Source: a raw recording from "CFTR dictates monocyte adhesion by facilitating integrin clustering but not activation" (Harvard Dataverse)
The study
The authors examine how the chloride channel CFTR, mutated in cystic fibrosis, bears on monocyte adhesion and integrins. In the flow-chamber assay, monocytes are filmed on three experiment days with or without the chemokine CCL2 and with 0, 10 or 50 µM CFTR inhibitor.

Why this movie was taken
It is one field of many, recorded to compare monocyte behaviour under flow between conditions; it was not chosen for what it shows. Here CCL2 is present with 10 µM inhibitor (compound and timing not recorded); no addition during the movie is recorded. The paper describes a P-selectin and ICAM-1 coating. The monocytes' source is not recorded for this assay. Greyscale is transmitted light with DIC-like relief; integrins are not labelled. Dark bands at top or bottom appear to be channel walls. Flow runs right to left (inferred). Shear stress and time since perfusion began are unknown, and cell density differs between fields. 512 x 512 px, about 0.97 µm per pixel (inferred); 30 raw frames, 0.1 s apart (rate inferred), 0 to 2.9 s, without registration or shading correction. 'Adherence' names the assay, not each cell's behaviour.

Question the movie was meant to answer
With CCL2 and 10 µM CFTR inhibitor, which monocytes in this field stay in place and which move under flow during these 3 s?

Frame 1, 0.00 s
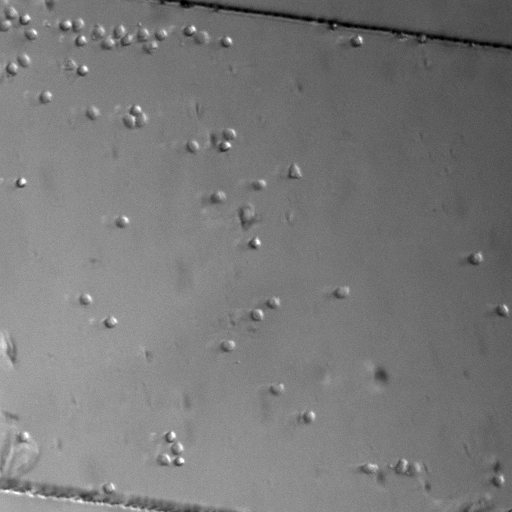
Monocytes are sitting in a flow channel whose floor stands in for inflamed endothelium. Normally, PSGL-1 on the monocyte makes brief bonds with P-selectin, slowing the cell and letting it roll. CCL2 then acts through its receptor CCR2 to activate and cluster β2 integrins, chiefly LFA-1, so that together they grip ICAM-1 firmly enough to resist the drag of flow. Work on CFTR-deficient monocytes reports that chemokine still activates their integrins but fails to cluster them, which weakens adhesion (PMC13685610), so the inhibitor tests whether the channel supports that arrest step. One field without its controls cannot settle this; it can show only which cells hold and which move.

At this moment several dozen monocytes lie at or near the coated floor, mostly single and spread out, with a crowd along one wall toward the downstream end and a few touching groups of two to four. Most are compact and round, roughly 10–13 µm across, with little sign of flattening, which fits rolling, recently arrested or merely settled cells. A few are oval or angular, perhaps deformed by drag or beginning to change shape. Clustering could reflect capture of cells by neighbours, slower flow near the wall, or chance settling. A blurred body probably lies out of the focal plane. Sharp focus places a cell near the floor but does not prove integrin adhesion; the next frames must show who stays.

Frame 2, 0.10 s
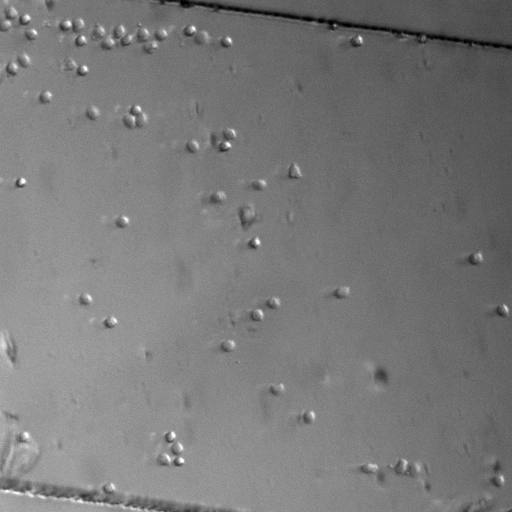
Nearly all the monocytes are holding their positions over this tenth of a second, whether single, in a touching group or in the crowd along the wall. Two may already be yielding: the isolated round cell nearest the downstream edge and a compact mid-channel cell below the blurred body each edge downstream by about 0.2–0.35 µm, more than their neighbours. The oval and angular cells keep their outlines, so drag is not visibly stretching or tipping them.

If flow is running at a shear typical of such assays (around 1 dyn/cm², not recorded here), an untethered cell skimming the floor would travel tens of micrometres in this time. The cells in view are therefore probably restrained, but the bond is not identified. Leukocytes on immobilised P-selectin can roll at only 1–2 µm/s (PMC3102115), far less than a micrometre per interval, so slow rolling and LFA-1–ICAM-1 arrest would still look alike. Very weak or stopped flow would also leave cells in place, and no passing cell shows here that fluid is moving. Only displacement accumulated over the coming seconds can separate these.

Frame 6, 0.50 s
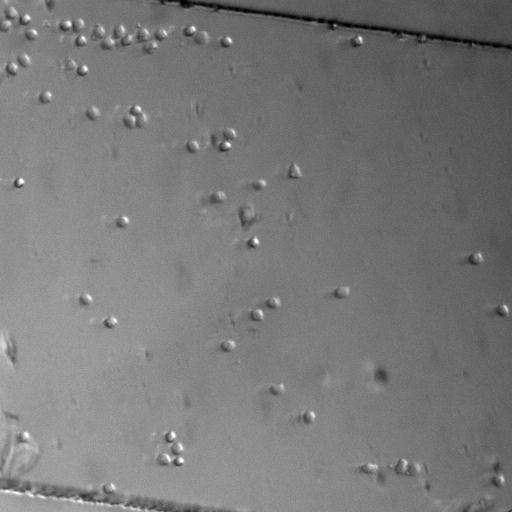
Two monocytes now separate themselves from the rest by creeping downstream, probably rolling slowly. The isolated round cell nearest the downstream edge shifts by a little over 1.5 µm in 0.4 s, about 4 µm/s, in small steps in one direction. A compact cell in mid-channel, just below the blurred body, moves the same way by almost 1.5 µm. Nearby monocytes do not share the drift, so stage movement cannot explain it.

The flow driving them is now visible: between 0.2 and 0.3 s a passing body, probably a cell carried above the floor, streaks past from the upstream side at roughly 4 mm/s. Stopped flow is excluded, and the creeping cells travel about a thousand times more slowly than that stream, so bonds must be holding them back. This fits PSGL-1–P-selectin bonds breaking at the trailing edge while new ones form ahead, although a weakly held cell being dragged could look similar.

The other monocytes, including the groups and the wall crowd, show no clear displacement under the same flow. At most they are moving more slowly than the leading roller, and integrin arrest is probable but unproven. Whether CFTR inhibition left these two cells rolling cannot be judged without controls.

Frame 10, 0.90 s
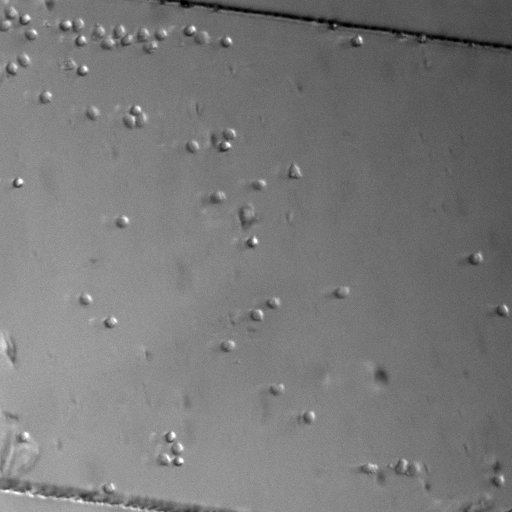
The same two monocytes keep moving downstream while most of the rest hold, so the split between moving and held cells is persisting. The cell nearest the downstream edge advances roughly 1 µm more in 0.4 s, about 2.5 µm/s. The compact mid-channel cell covers about 0.8 µm, nearly all of it early, then slows below 1 µm/s, as if it had briefly gained bonds. Neither jumps or detaches. Such slow, halting travel fits a cell held by several short-lived bonds at once, probably PSGL-1–P-selectin, perhaps with partly engaged LFA-1 adding brake. True rolling would also turn the cell, which I cannot confirm here.

A third cell now shows itself: the small lower member of the foursome near the lower wall has crept about 0.7 µm since the start, less than 1 µm/s. Another body streaks past at 0.7–0.8 s, so drag is being applied throughout.

The neighbouring singles, the other groups and the wall crowd stay put, as do the angular cells. After 0.9 s their speed must be well below 1 µm/s, too slow for ordinary P-selectin rolling. This strengthens the case for firm adhesion, probably LFA-1 on ICAM-1. Differences in bond number, integrin activation or clustering could explain why a few cells creep beside held ones.

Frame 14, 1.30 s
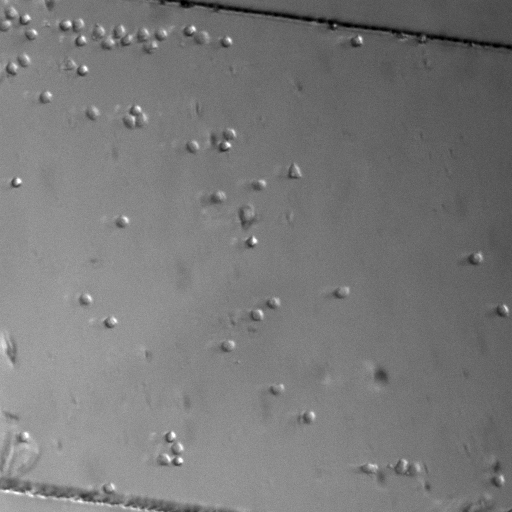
The two faster creeping monocytes are still moving and still not arresting, so whatever holds them is slowing them without locking them down. The cell nearest the downstream edge moves in a stop-and-go way: it nearly stalls at about 1 µm/s until 1.1 s, then gains about 1.4 µm in 0.2 s, roughly 7 µm/s, and has now travelled about 4.5 µm since the start. The compact mid-channel cell gains only about 0.6 µm. Such uneven progress probably reflects a handful of bonds forming and breaking at random, each loss letting the cell slip forward until others take the load.

Both movers look small, round and sharply shaded, which may mean less contact with the coating and fewer bonds sharing the drag. That is a guess, since similar-looking cells nearby stay put. The small lower cell in the foursome near the lower wall creeps on at about 1 µm/s and has moved about 1 µm in all.

The remaining singles, the other groups and the upper wall crowd hold, lowering their speed limit to well under 1 µm/s. That favours firm adhesion, probably through LFA-1, though receptor identity and any effect of the inhibitor remain untested here.

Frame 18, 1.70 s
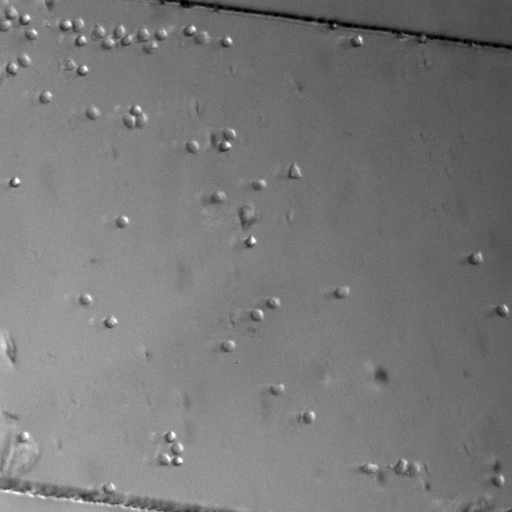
The two faster creeping monocytes keep rolling or being dragged, so their bonds still seem to form about as fast as they break. The cell nearest the downstream edge advances about 1.5 µm in 0.4 s, about 4 µm/s, bringing its total to roughly 6 µm, while the mid-channel cell gains about 1 µm. If the leader were rolling without slipping, it would have turned by roughly 60° so far, but a smooth round cell shows no surface mark to prove it. Further bodies streak past at 1.4–1.6 s, so flow continues.

In other work on lymphocytes, chemokine held on the surface is described as engaging integrins in under a second, but T cells meeting CCL25 needed several seconds (PMC11271479). The leader's continued travel therefore only hints at too little LFA-1 activation or clustering, too few bonds, or little CCL2 contact; blocked CFTR is only one possible cause.

Nearby singles and the wall crowd hold, consistent with firm adhesion, and so do the cells along the lower wall. The small lower member of the foursome is the exception, creeping on to about 1.4 µm in all.

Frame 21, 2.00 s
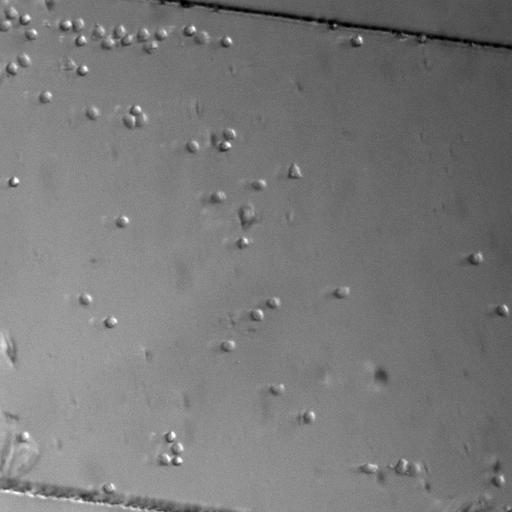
The mid-channel monocyte just below the blurred body has suddenly slipped its hold. It quickens to about 5 µm/s up to 1.9 s, then lurches roughly 6 µm downstream within the next 0.1 s, over half a cell diameter. Its image is dimmer and softer, with a faint trace left where it stood before and little smear between. The jump therefore probably lasted much less than 0.1 s, faster than the 60–70 µm/s average, and the cell was already braked again when the interval ended.

This fits the sudden loss of a load-bearing attachment. In neutrophils on P-selectin, breaking a single membrane tether produces such a forward microjump (PMC4928115); here a tether would be too thin to see, and several bonds failing together is also possible. A fully free cell would have been carried much farther in this stream, where bodies above the floor pass at several millimetres per second.

A round body, probably a monocyte, has also appeared at the upstream edge beside the lower wall, resolved rather than streaked, so it has just been slowed there.

The leader near the downstream edge creeps on at about 3 µm/s and the small foursome cell at about 1 µm/s. The other monocytes hold, so this was local bond failure rather than a general flow surge.

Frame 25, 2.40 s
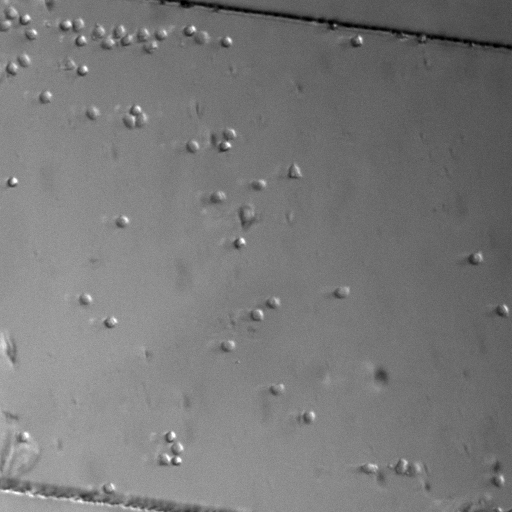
The mid-channel monocyte has been caught again: after its slip it returns to a slow creep rather than being swept away. It advances about 3 µm over 0.4 s, averaging roughly 8 µm/s, far slower than the lurch but still faster than before it. Fresh PSGL-1–P-selectin bonds probably formed as the body met new coating, or a remaining tether stopped it. Either fits a cell that stayed close to the floor, and weakens the idea of full release. Its outline becomes compact and sharply shaded again, as expected of a slowly moving cell, though rotation cannot be measured.

A second capture is under way at the upstream edge beside the lower wall. The newly arrived body, probably a monocyte, drifts only about 3–4 µm between 2.1 and 2.4 s and slows as it goes, so it is tethered, probably by P-selectin, in the same flow that sweeps free bodies past.

The leader near the downstream edge gains a little over 1 µm, roughly 3 µm/s, still without arresting, and the small lower cell of the foursome creeps another 0.5 µm, closing on its neighbour. Nearby singles, the other groups and the wall crowd hold. The slip led to neither detachment nor firm arrest in view, and its cause, including any part played by CFTR inhibition, remains open.

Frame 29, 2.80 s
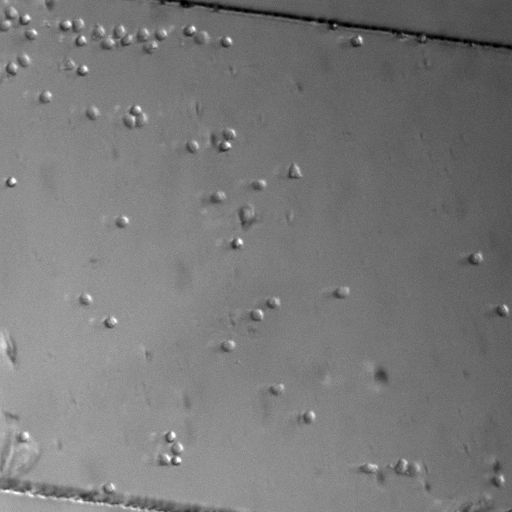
The newly tethered cell at the upstream edge beside the lower wall has lost its hold. It was still creeping at 2.4 s; by 2.5 s its place is empty, and a streak runs downstream from there along the lower side of the channel, covering about 150 µm in each further tenth of a second, roughly 1.5 mm/s. It had stayed less than half a second, as expected of a few P-selectin bonds that break before LFA-1 can take over. Its speed shows what an unbound cell does here, and is slower than other passing bodies, probably because it travels close to the floor or side wall.

The mid-channel monocyte stays caught and is being braked. It creeps about 2.5 µm in 0.4 s, but most of that comes in the first half; by the end it moves at 2–3 µm/s, back near its pace before the slip. New bonds are probably accumulating, though this is not arrest.

The leader near the downstream edge gains a little over 1 µm, about 3 µm/s, and the small foursome cell keeps creeping at below 1 µm/s. Nearby singles, the other groups and the wall crowd have now held for 2.8 s, limiting them to a small fraction of a micrometre per second. That favours firm adhesion, but whether CFTR inhibition changed the fraction that arrests needs the control fields.

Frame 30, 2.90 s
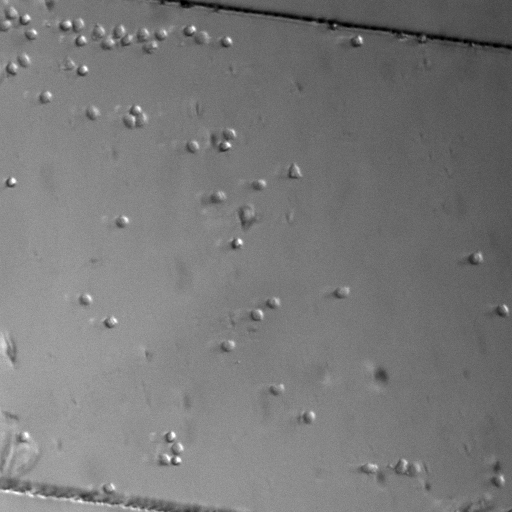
The moving monocytes creep on in this last tenth of a second by about 0.2 µm each, roughly 2 µm/s for the mid-channel cell and the leader, so neither has arrested. The mid-channel cell stays caught and compact after its slip and is now as slow as before it, which suggests its bonds have been rebuilt.

Over the whole 2.9 s, three of the monocytes present from the start clearly move. The leader creeps a little under 10 µm; the mid-channel cell goes about 17–18 µm, with a third of its path covered in one slip; the small lower cell of the foursome creeps almost 3 µm. A fourth cell was held at the upstream edge for less than half a second and then swept off. All behave like cells on short-lived bonds, probably PSGL-1–P-selectin, without enough LFA-1 grip to stop. Nearly all the others, including the remaining groups and the wall crowd, hold under flow that carries free bodies past at millimetres per second. Firm integrin adhesion is therefore probably still possible with 10 µM inhibitor, if the inhibitor was active and adhesion followed its addition. Without a matching CCL2 field lacking inhibitor, CFTR's contribution remains unmeasured.

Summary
Monocytes normally slow under flow as PSGL-1 bonds briefly with P-selectin. CCL2, through CCR2, can then activate and cluster LFA-1 to grip ICAM-1 and stop the cell. From 0 to 2.9 s most of several dozen monocytes hold, including the crowd along the upper wall, probably by integrin adhesion. Flow is running throughout: free bodies streak past toward the downstream side at up to about 4 mm/s.

The cell nearest the downstream edge creeps a little under 10 µm, averaging about 3 µm/s in stop-and-go steps. A mid-channel cell creeps at 2–3 µm/s, lurches about 6 µm between 1.9 and 2.0 s, is caught again at once, and ends 17–18 µm downstream. A load-bearing tether or several bonds probably failed, then remaining or new bonds braked it. The small lower cell in the foursome near the lower wall creeps almost 3 µm (1 µm/s). A cell arriving at the upstream edge is held from about 2.0 to 2.4 s, then breaks free and is swept off at about 1.5 mm/s. No mover clearly arrests.

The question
Largely answered for movement. Three resident monocytes move: the cell nearest the downstream edge, the mid-channel cell below the blurred body, and, more slowly, the small lower member of the foursome. A fourth is only briefly tethered at the upstream edge. Comparing 0.00, 1.70 and 2.90 s shows the first three; 1.9–2.0 s holds the slip, and 2.0–2.5 s the brief capture and loss. Almost all other in-focus monocytes stay in place to within about 0.1 µm, including the wall crowd and other groups.

The movie does not show which bonds hold them. In one same-day field with neither CCL2 nor inhibitor, nearly nine in ten tracked cells creep, at a median of about 2 µm/s, much like the movers here; in another field of this condition about one in eight do. That fits CCL2-driven arrest persisting with 10 µM inhibitor, but single fields at different densities are weak evidence. With unknown shear, inhibitor timing and perfusion history, and no CCL2 field without inhibitor examined, it cannot show whether CFTR inhibition changed adhesion.

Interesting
First, the three resident movers are among the smaller, sharply shaded cells. Smaller contacts may carry fewer bonds, or these may be a different subset or contaminating cell type. Confidence is low: only three cells move, and similar ones hold. Measure size against speed across fields, and stain for subset markers, PSGL-1 and CCR2.

Second, the mid-channel cell jumps in well under 0.1 s, creeps at roughly 8 µm/s, then slows to 2–3 µm/s within about 0.7 s. The slip is certain; its cause is not. Neutrophils make such microjumps when a single membrane tether breaks (PMC4928115). Film faster with a membrane dye, and compare P-selectin alone with P-selectin plus ICAM-1, with and without LFA-1 blockade.

Third, one foursome member creeps while its neighbours show no clear shift, so grouping does not ensure arrest. Bond number, integrin activation or clustering may differ between adjacent cells; work on CFTR-deficient monocytes points to clustering (PMC13685610). Confidence in the motion is good, in the cause low. Image β2 activation and clustering during flow, with control and inhibited cells, and track them for minutes.

